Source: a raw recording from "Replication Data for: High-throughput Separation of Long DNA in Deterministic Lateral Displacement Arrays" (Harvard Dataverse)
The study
The authors pump purified, dye-stained DNA of different lengths through PDMS micropillar arrays designed to sort by size (deterministic lateral displacement), varying pressure, concentration and device. There are no cells or enzymes; motion is passive transport in flow.

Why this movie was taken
It is one of a series of inlet and outlet recordings at several pressures, used to measure the lateral distribution of DNA across the channel. The sample mixes phage T4 DNA (166 kbp, 8 µg/mL) with phage lambda DNA (48.5 kbp, 24 µg/mL) in about 1x TE with Pluronic. Grey is widefield FITC fluorescence of YOYO-1-stained T4 DNA only; lambda DNA was filmed separately. Pillars are unstained (pitch about 18 µm, gaps 2.8 µm, row shift 1/50). View: array inlet, sample fed along one side beside DNA-free buffer; flow bottom to top (inferred). Pressure 100 mbar, about 640 µm/s in the gaps. 10x, 1.6 µm/pixel; 148 consecutive frames, 101.7 ms apart, 15 s. The 100 ms exposure blurs moving DNA, and apparent pattern motion may be aliased. Flow start time is unknown.

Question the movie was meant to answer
Where across the array width does the T4 DNA lie at the inlet at this pressure, and is the stream steady over time?

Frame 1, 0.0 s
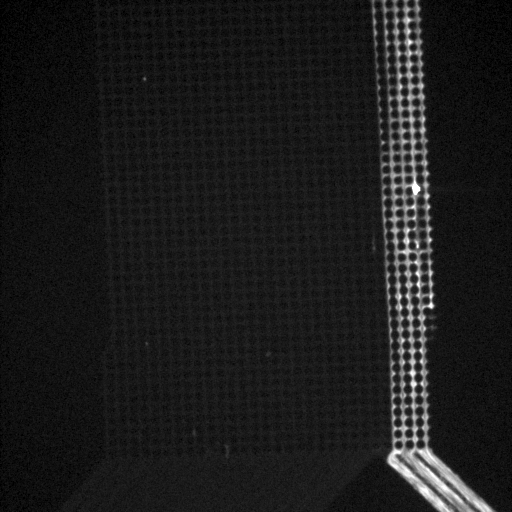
The system is a flowing solution of two purified phage DNAs, of which only T4 is visible, through its YOYO-1 stain; lambda is present but unseen. At rest, a T4 molecule is a loose coil a micrometre or more in radius, comparable to the 2.8 µm gaps. In deterministic lateral displacement, coils above a critical size are bumped from lane to lane along the tilted pillar columns, while smaller ones follow the average flow. At about 640 µm/s, the shear probably stretches T4 faster than it can relax, so its effective size may depend on flow. The recording tests where T4 sits across the inlet and whether it stays there.

At present T4 DNA enters from its side channel and fills four lanes along one edge, the outermost only partly, in a band roughly 60 µm wide. The neighbouring buffer carries a few isolated spots and streaks, probably stuck DNA because they are not smeared by flow. Downstream the band leans with the columns, its outermost buffer-side lane fades, and a lane is gained beside the wall. This does not yet show bumping. Brightness differs between gaps, so DNA is not uniformly distributed, whereas the dark stripes in the feed may belong to the channel, because fainter stripes also run through the DNA-free buffer inlet. One intense, compact clump, probably aggregated or entangled DNA, seems lodged between pillars, because anything carried by the flow would smear during the exposure.

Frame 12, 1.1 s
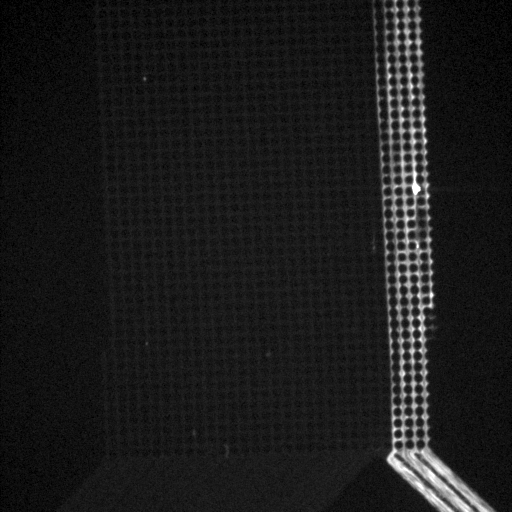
The T4 stream holds its place over this second: it fills the same lanes from the entrance onward, and the faint buffer-side lane persists. Brightness at individual pillar gaps flickers because denser and sparser patches of DNA travel downstream along each lane, at about 250–300 µm/s in the inner lanes and 400 µm/s in the edge lane. DNA therefore moves a few hundred micrometres in this time, and much of the pattern is being maintained by new molecules.

The bright clump has not moved, supporting lodging. A bright hook of DNA reaches it from the neighbouring buffer-side lane, and a tail trails downstream. DNA arriving through the hook brightens just upstream of the clump at 0.4–0.5 s, and the tail brightens about 0.2 s later. This suggests that much of the tail is DNA passing the clump rather than a strand tethered to it, although drag may also be stretching some entangled DNA. The lane upstream is dimmer down to a second stationary spot, perhaps because an obstruction there diverts flow.

The buffer-side spots and streaks stay in identical positions, as expected for stuck DNA.

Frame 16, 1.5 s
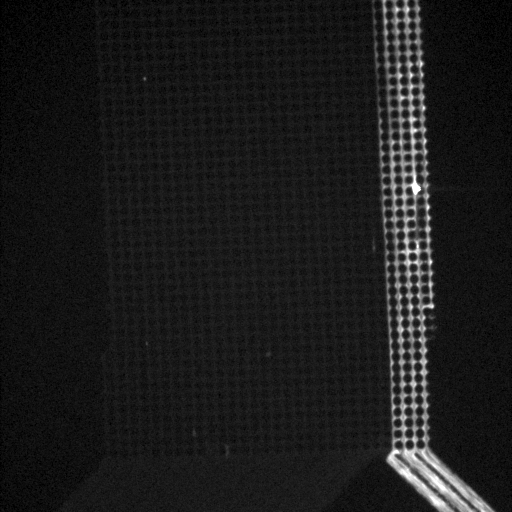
The T4 stream is in a steady state over these 0.4 s: the same lanes stay filled, the faint buffer-side lane persists, and the lodged clump with its downstream tail does not move. Gap brightness varies only slightly, and the dark stripes in the feed keep their places. Similar evenly spaced stripes run through the DNA-free buffer inlet, so the feed stripes are probably unstained structures in the channel rather than passing DNA-poor patches.

A persistent feature about a third of the way along the visible array deserves notice. There T4 crosses sideways through a bright gap into a lane that opens beside the wall, and fills it from then on. As the tilted columns lean away from the wall, fluid probably has to enter this new lane, carrying DNA with it. This transfer runs opposite to bumping, so the stream's wall-side edge probably reflects boundary flow as well as size sorting. Faint DNA just upstream of the crossing stays put, perhaps slow or stuck in narrow wall pockets.

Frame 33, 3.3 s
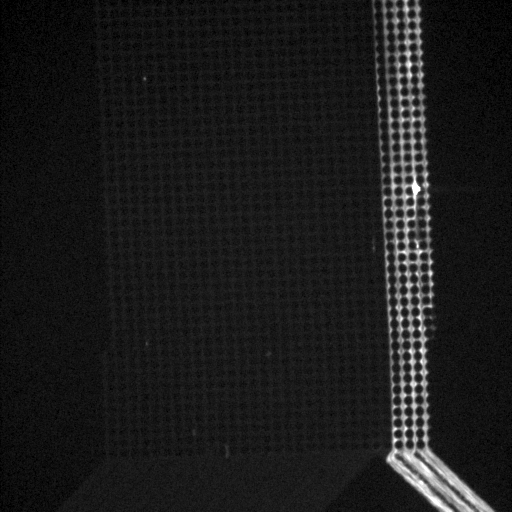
The T4 stream stays steady over these 1.8 s. Its outer edges do not shift and the faint downstream buffer-side lane remains. At 250–300 µm/s, DNA in the inner lanes has probably crossed about two-thirds of the view in this time, so most of the stream has been replaced. Runs of neighbouring gaps brighten and dim as patches pass, without moving the edges, which suggests small fluctuations in DNA supply rather than a change in sorting.

Near the downstream end, a compact knot of DNA sits in the cross-gap between successive pillars from about 1.6 to 2.4 s while patches pass it along the lanes. It is probably snagged or entangled DNA, held where the fluid between pillars is slowest.

The clump still receives DNA through the hook from the neighbouring lane, which enters one row nearer or farther as patches pass. The line between the second spot and the hook stays faint throughout, as expected for a DNA-poor wake behind a partial blockage. The clump shows no clear growth.

The wall crossing persists, dimmer now but within its usual flicker, and the wall-pocket spots stay put.

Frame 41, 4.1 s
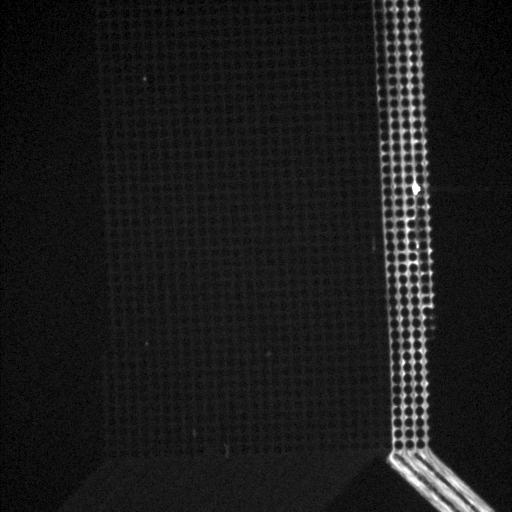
The T4 stream remains steady over these 0.8 s, with the same lanes filled and the feed stripes in place. The wall crossing is bright again, so its dimming was flicker, not failing transfer.

The hook that feeds the lodged clump weakens at about 3.7–3.9 s and is bright again by 4.1 s, while the faint wake behind the second spot does not brighten in exchange. Less DNA therefore arrived for a moment, rather than changing to another route. The clump's tail shortens by the end, shortly after the supply fell, and the clump itself neither moves nor clearly grows.

What makes entanglement plausible is crowding. From the stated concentrations and typical coil sizes, T4 and lambda coils together should fill roughly the whole solution volume, so neighbours probably interact. Molecules also pass successive gaps in less than a tenth of a second. A relaxation time of 1.4 s has been used for lambda DNA in similar arrays [PMC10893274], and T4 should be slower, so stretching probably carries over between gaps. This widefield view cannot show individual molecular shapes to test that.

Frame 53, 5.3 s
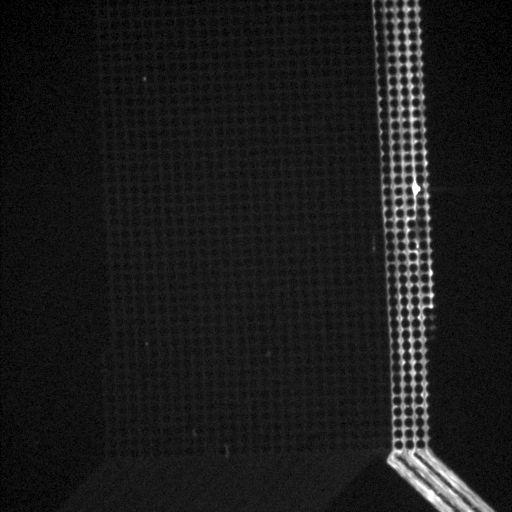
The T4 stream stays steady over these 1.2 s, with the same lanes filled and the feed stripes in place. At the wall crossing, DNA gathers as a compact knot at the turn from about 4.3 to 4.7 s, then dims and brightens again. It lasts longer than free transit through one gap, so DNA is probably slowed or briefly held there. The lodged clump still receives DNA through the hook from the neighbouring lane, and its downstream tail is brighter now, but not beyond what flicker could produce.

Along the columns, the outermost buffer-side lane enters partly filled and loses about two-thirds of its signal by the downstream end, and the next lane about half, while lanes nearer the wall keep theirs. Buffer therefore probably enters the edge lane as DNA passes toward the wall, as expected for molecules that largely follow the average flow. Lambda DNA thins in the same way in a companion recording at 200 mbar, so this is not particular to T4. Diffusion is probably too slow to explain it: a T4 coil should wander only a few micrometres while crossing the view, well under one lane. With fewer than one row-shift cycle visible, this inlet view cannot settle T4's sorting mode.

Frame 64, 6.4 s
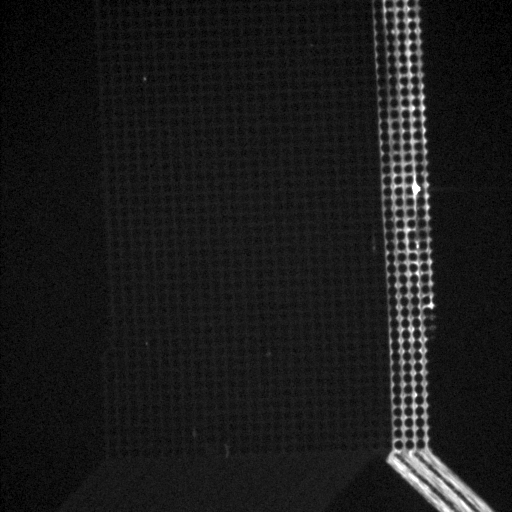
The T4 stream remains steady over these 1.1 s, with the same lanes filled and the lodged clump in place. Upstream of the clump, the hook does not disappear: by 6.3–6.4 s DNA crosses from the neighbouring lane one row farther upstream and then runs straight to the clump. The wake behind the second spot stays faint, so the obstruction there persists.

At the wall crossing, DNA now brightens as a compact knot where it enters the new lane, while the link feeding it looks weaker. This knot comes and goes within the interval, so it probably marks slowed or briefly held DNA rather than lasting buildup. A second knot, between pillars a few rows upstream of the second spot, stays from about 5.7 to 6.2 s, so holding is not confined to the turn.

The gaps flicker while the feed stripes keep their places. Because most bright patches travel downstream with the flow, and the entrance lanes vary about as much as the feed, uneven supply is the simpler cause. In other work, crowded long DNA in pillar arrays develops elastic waves, but at 400 µg/mL and only after about 50 rows [PMC10893274], more rows than this view contains.

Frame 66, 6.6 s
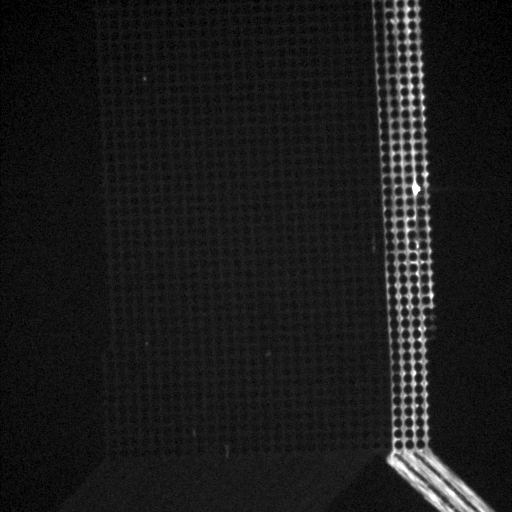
The T4 stream stays steady over these 0.2 s, with the same lanes filled, while local holding sites change quickly. The knot at the wall crossing persists briefly, then disperses, leaving the new lane filled. Freely moving DNA would probably have travelled two or three pillar rows in that time, so the knot was either held DNA that let go or a spot resupplied until its feed weakened. Its loss supports transient holding over buildup.

Upstream of the lodged clump, the hook's main crossing moves back one row toward the clump, while the faint line in the wake of the second spot is unchanged. Length helps interpret that line: T4 DNA is about 56 µm long, and saturating YOYO-1 adds up to about 36% [PMC3799460], whereas the clump lies about five rows, or 80 to 90 µm, beyond the second spot. A single T4 anchored at the spot probably could not span this gap, so the faint line is more likely DNA leaking past the spot, or several entangled molecules.

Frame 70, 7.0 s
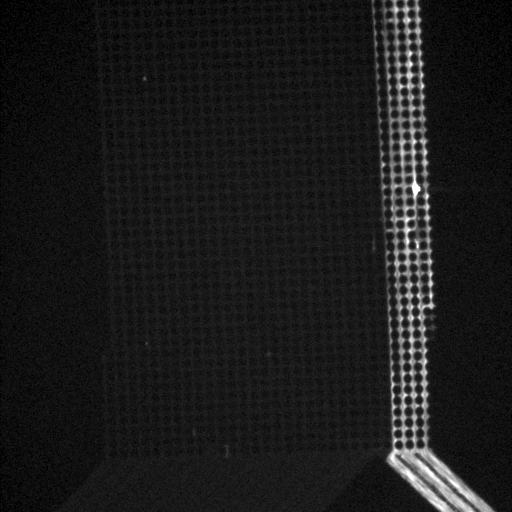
The T4 stream stays steady over these 0.4 s: its edges, the feed stripes and the lodged clump with its tail all keep their places.

The wall crossing fills and empties again. The sideways gap brightens first, then a knot forms where DNA enters the wall-side lane, and it is already fading by the end. At the same time a bright knot sits in a cross-gap near the downstream end of the view, well away from the wall, from 6.6 s to the end of the interval. Slow fluid beside the wall is therefore not needed for holding. Molecules turning sharply, or straying into the slow fluid between successive pillars, could pile up or catch briefly in either place. Pulsed arrival alone remains possible at the turn, but less so for the second knot, which stays still while patches pass it.

Near the second stationary spot, a bright sideways link just upstream of it dims, while DNA linking the spot to the neighbouring lane brightens, and the hook toward the clump persists. This fits that spot being another partial obstruction from which DNA takes changing detours, though the changes are close to ordinary flicker, and entangled strands shifting around pillars could look the same.

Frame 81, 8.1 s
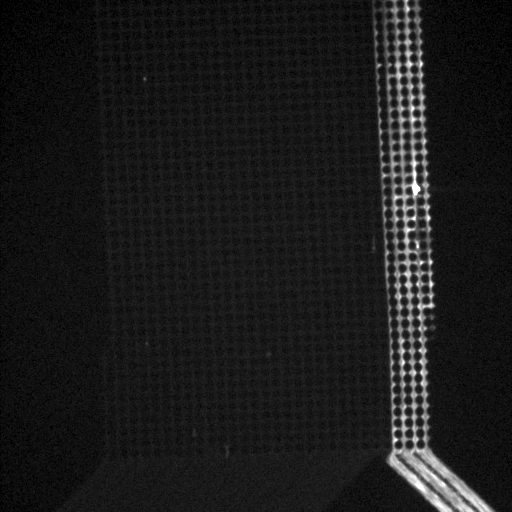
The T4 stream stays steady over these 1.1 s, with its edges, the feed stripes and the lodged clump unchanged.

The sparse buffer-side lane now carries a bright patch of DNA that appears progressively farther downstream, covering about nine pillar rows between 7.0 and 7.8 s at roughly 190 µm/s, with a brief pause. The patch keeps to its lane, as expected when less than one row-shift cycle is covered. It is slower than most DNA around it: ordinary patches move at about 400 µm/s in this lane, 250–300 µm/s in the inner lanes and 200 µm/s beside the wall. These speeds are plausible, since fluid at 640 µm/s in a 2.8 µm gap must slow as it spreads between pillars, averaging perhaps 200 µm/s. The slow patch may be compact or entangled DNA that catches on pillars. At these speeds DNA crosses the view in about two to three seconds in most lanes.

Upstream of the clump, the hook again shifts between rows and weakens and strengthens, while the downstream tail lengthens briefly near 7.9 s without lasting growth, so DNA still takes changing routes around the blockage.

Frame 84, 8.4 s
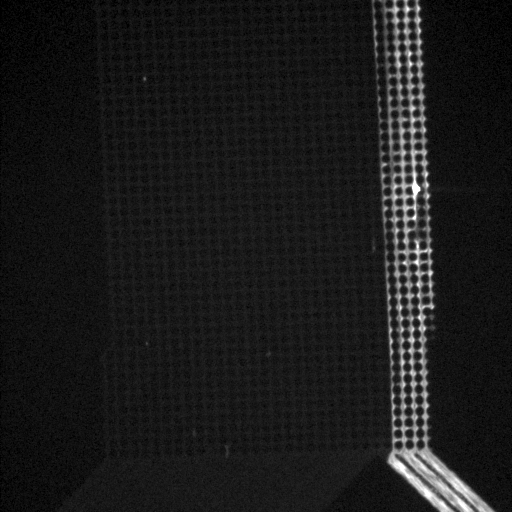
The T4 stream stays steady over these 0.3 s: its edges, the feed stripes and the clump's position do not change, while DNA again shifts route around the two stationary sites. At the second spot, DNA brightens along the lane just upstream, and a sideways link toward the wall-side lane strengthens by the end. Downstream of the spot the lane stays dim, until the hook from the opposite neighbouring lane joins it two or three rows before the clump.

This pattern suggests that the spot itself partly blocks its lane, shedding DNA to either side and leaving a DNA-poor wake that the hook refills. Fluid may still leak past the spot while long coils are held back. The shift is brief and close to ordinary flicker, so it favours this reading without excluding entangled strands.

At the wall crossing, the sideways link dims at about 8.2 s and then recovers, with no clear change in the filled lane downstream, so delivery fluctuates without lasting buildup.

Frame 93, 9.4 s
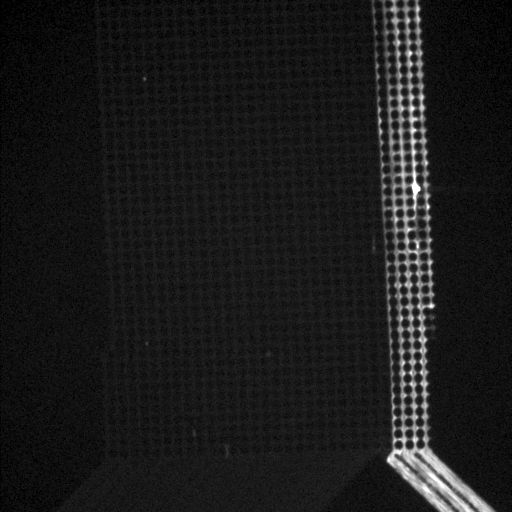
The T4 stream stays steady over this second, keeping its edges and the feed stripes, but the lodged clump now trails more DNA. Its downstream tail, at first bright for only a few rows, extends by about 9.0 s into a narrow, nearly straight line along its lane and stays so to the end, longer-lasting than most flicker here. The bright stretch spans up to six rows, about 100 µm, more than one extended T4 molecule. It is therefore probably DNA leaking past the clump along one streamline, or several entangled molecules drawn out by drag while still tethered. The clump itself neither moves nor visibly shrinks, so detachment is not shown.

Upstream, the hook shifts into a stepped path close to the second spot and is strong around 9.1–9.2 s. The lane just before the clump stays bright through 9.4 s even as the hook thins. The long tail thus coincides with ample supply, and leakage explains it without needing DNA stored in the clump.

At the wall crossing, the knot brightens, fades and returns, again consistent with transient holding.

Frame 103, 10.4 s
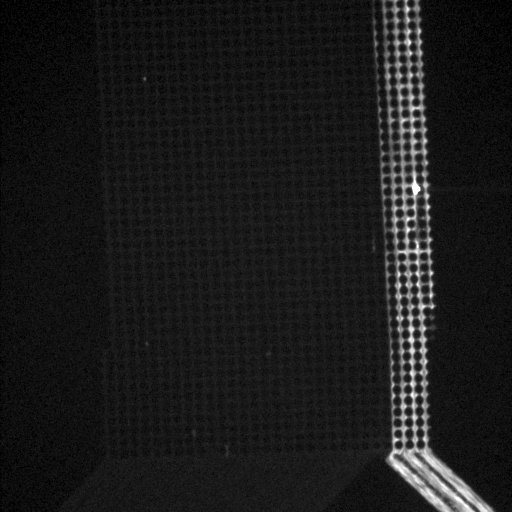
The T4 stream stays steady over this second, with its edges and the feed stripes in place, while the lodged clump loses most of its long downstream tail. The bright line shortens to a stub of a row or two by the end, yet the clump neither moves nor visibly shrinks. Steady drag should keep a tethered strand extended, and nothing suggests the flow slowed. DNA arriving just upstream of the clump dims from about 9.6 s, and the tail dims after it, as it should if the tail is mainly DNA leaking past. The clump's output therefore follows its supply, even though the hook, which shifts between rows, does not reflect that supply on its own.

The wall-crossing knot stays bright on and off until about 10.1 s, longer than free transit through one gap, supporting temporary holding or continued resupply rather than permanent capture. Farther downstream, another knot sits in the cross-gap between the clump's lane and the wall-side lane from about 9.7 to 10.3 s while neighbouring patches pass, probably snagged or entangled DNA.

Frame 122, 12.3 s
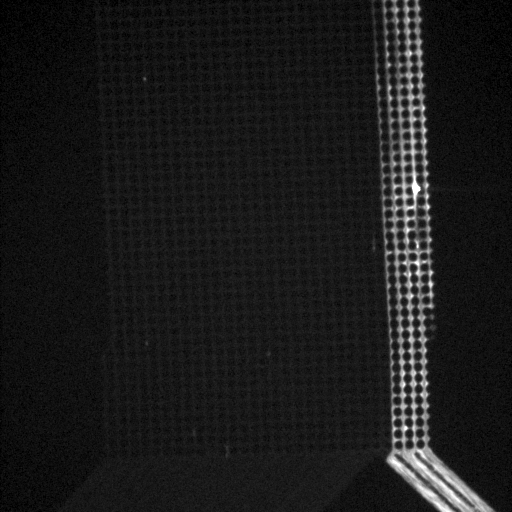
The T4 stream stays steady over these 1.9 s, with the same lanes filled and the feed stripes in place. At 250–300 µm/s, DNA in the inner lanes has crossed the view four or five times since recording began, so the stream's edges are being maintained by fresh DNA.

The wall crossing runs through another clear cycle. A knot forms at the turn by 10.7 s and stays to 11.0 s as the sideways link weakens and the next few wall-side gaps brighten. By 11.4 s the knot has gone. This order suggests that DNA gathers briefly at the turn and is released into the new lane, though pulsed supply still fits. Another knot, in the cross-gap a row or two upstream of the second stationary spot, persists from about 11.6 s and is dimming by the end, so holding also occurs inside the array.

The lodged clump regains part of its tail, clearest around 11.7 s, without moving or visibly shrinking. The tail again follows brighter DNA just upstream of the clump, so leakage past it is more likely than one permanently tethered strand. DNA still arrives through the hook, which by 12.2–12.3 s crosses mainly at the row nearest the clump.

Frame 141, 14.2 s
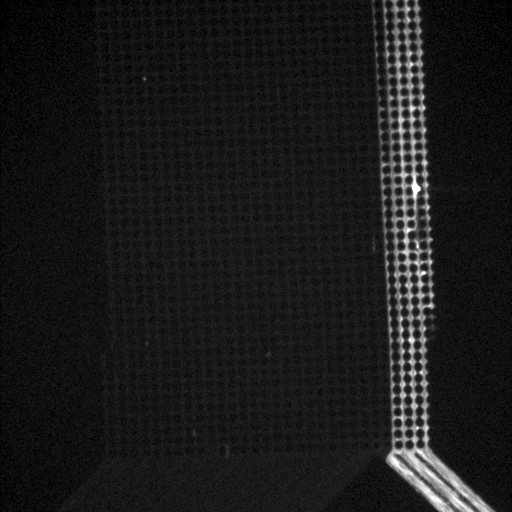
The T4 stream stays steady over these 1.9 s, so the recording is close to answering its question. T4 enters as four lanes at one edge, the outermost only partly filled, about a tenth of the array width, and its edges have held to within a micrometre for 14 s. Outlet positions at this pressure could therefore be compared with a fixed starting band.

DNA reaches the lodged clump through the hook throughout, crossing nearest the clump at about 12.6 s and one or two rows farther upstream by 13.3–13.9 s. The tail brightens with either entry and is shorter by the end. This favours DNA passing or leaking around the clump wherever it joins the lane, although these swings barely exceed flicker. The clump's outline has not grown despite continuous supply, so lasting capture is probably slow, though its core is too bright to reveal small gains.

The wall-crossing knot forms by 12.9 s, lasts to 13.2 s and fades, another temporary hold.

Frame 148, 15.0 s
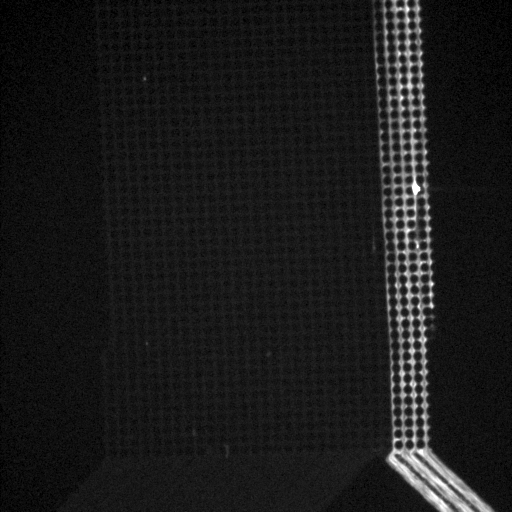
The T4 stream stays steady to the end, with the same lanes filled and the feed stripes in place. The recording therefore answers its question: over 15 s at 100 mbar, T4 occupies a narrow, stable, internally uneven band along one edge. Its sorting mode still needs the outlet.

DNA is again held briefly away from the turn. A compact knot two or three rows upstream of the second stationary spot, in the sideways link toward the wall-side lane, stays put from 14.2 to 14.5 s and has largely gone by 14.7 s. As it fades, the cross-gap one row downstream brightens, as if the DNA let go and caught again. Free DNA would probably have moved several rows in that time, so the knot was probably snagged or entangled molecules, though resupply at one spot could mimic this. It also sits between successive pillars, where fluid should be slowest.

The lodged clump remains without visible growth. DNA still reaches it through a weakened hook, and its tail stays short.

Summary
Pressure drives T4 and lambda DNA through pillar gaps similar in size to a resting T4 coil. In this array, coils above a critical size are bumped along the tilted columns, and smaller ones follow the average flow. YOYO-1 reports only T4. From 0.0 to 15.0 s, T4 entered in the same four lanes along one edge, the outermost partly filled. Patches of DNA travelled downstream at about 250–300 µm/s in the inner lanes, 400 µm/s at the buffer edge and 200 µm/s beside the wall, so the stream was renewed about every two to four seconds. About a third of the way along the view, some DNA crossed into a lane opening beside the wall, probably carried by fluid filling that lane. Compact knots formed and dispersed at this turn (for example 4.3–4.7, 6.3–6.9, 10.5–11.1 and 12.9–13.2 s) and between pillars elsewhere, probably DNA briefly held.

A DNA clump, probably aggregated or entangled, stayed lodged throughout without visible growth. DNA reached it by a hook from the neighbouring lane, entering at varying rows. Its tail lengthened by 9.0 s, shortened by 10.4 s and partly returned by 11.7 s, following the DNA arriving just upstream by 0.2–0.3 s.

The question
The movie answers clearly for this 15 s window. T4 DNA lies in a band about 60 µm wide, a tenth of the array width, against the sample-side edge. The frames at 0.0, 4.1, 7.0, 9.4 and 15.0 s show the same edges, which drift by less than a micrometre. Downstream the band leans with the columns, gains one wall-side lane and is about 75 µm wide, while its outermost buffer-side lane loses about two-thirds of its signal and the next lane about half. Its position is therefore steady, although its internal brightness fluctuates, and the few buffer-side spots are probably stuck DNA. The movie cannot show earlier start-up, slower drift, lambda's position or the sorting mode, which needs the outlet. A common empirical formula [PMC7770818] predicts a critical diameter near 0.6 µm here, smaller than a resting T4 coil, yet the edge-lane fading looks more like DNA following the flow; lambda fades similarly in a companion movie at 200 mbar. Brightness is not calibrated to concentration.

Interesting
First, the clump persists without visible growth while its tail follows the incoming DNA. DNA therefore probably leaks past it rather than accumulating. I am confident of the lodging, moderately so of the leakage. Shorter exposures at higher magnification, with sparse T4 labelled in a second colour, would separate tethered from passing molecules.

Second, knots stay still for 0.4–0.8 s at the wall turn and inside the array (1.6–2.4, 5.7–6.2, 6.6–7.0, 9.7–10.3, 11.6–12.4 and 14.2–14.5 s), while other DNA flows past. They sit mostly between successive pillars, where fluid is slowest. Crowded coils may snag or entangle there; pulsed supply could mimic some of them. Confidence is moderate for holding, low for its cause. Faster imaging and dilution would help: entanglement should weaken on dilution, whereas snagging of single molecules should not.

Third, the gaps flicker while the dark feed stripes persist. The flicker is mostly DNA patches carried in from an uneven feed, so elastic fluctuations are not needed; in other arrays elastic waves appear only after about 50 rows at higher concentration [PMC10893274]. The stripes keep the same spacing at other pressures and with lambda, and match stripes in the DNA-free buffer inlet, so they are probably part of the channel. I am fairly confident of both. Imaging upstream and running a small dye would confirm the stripes; outlet recordings at several concentrations would test elasticity.

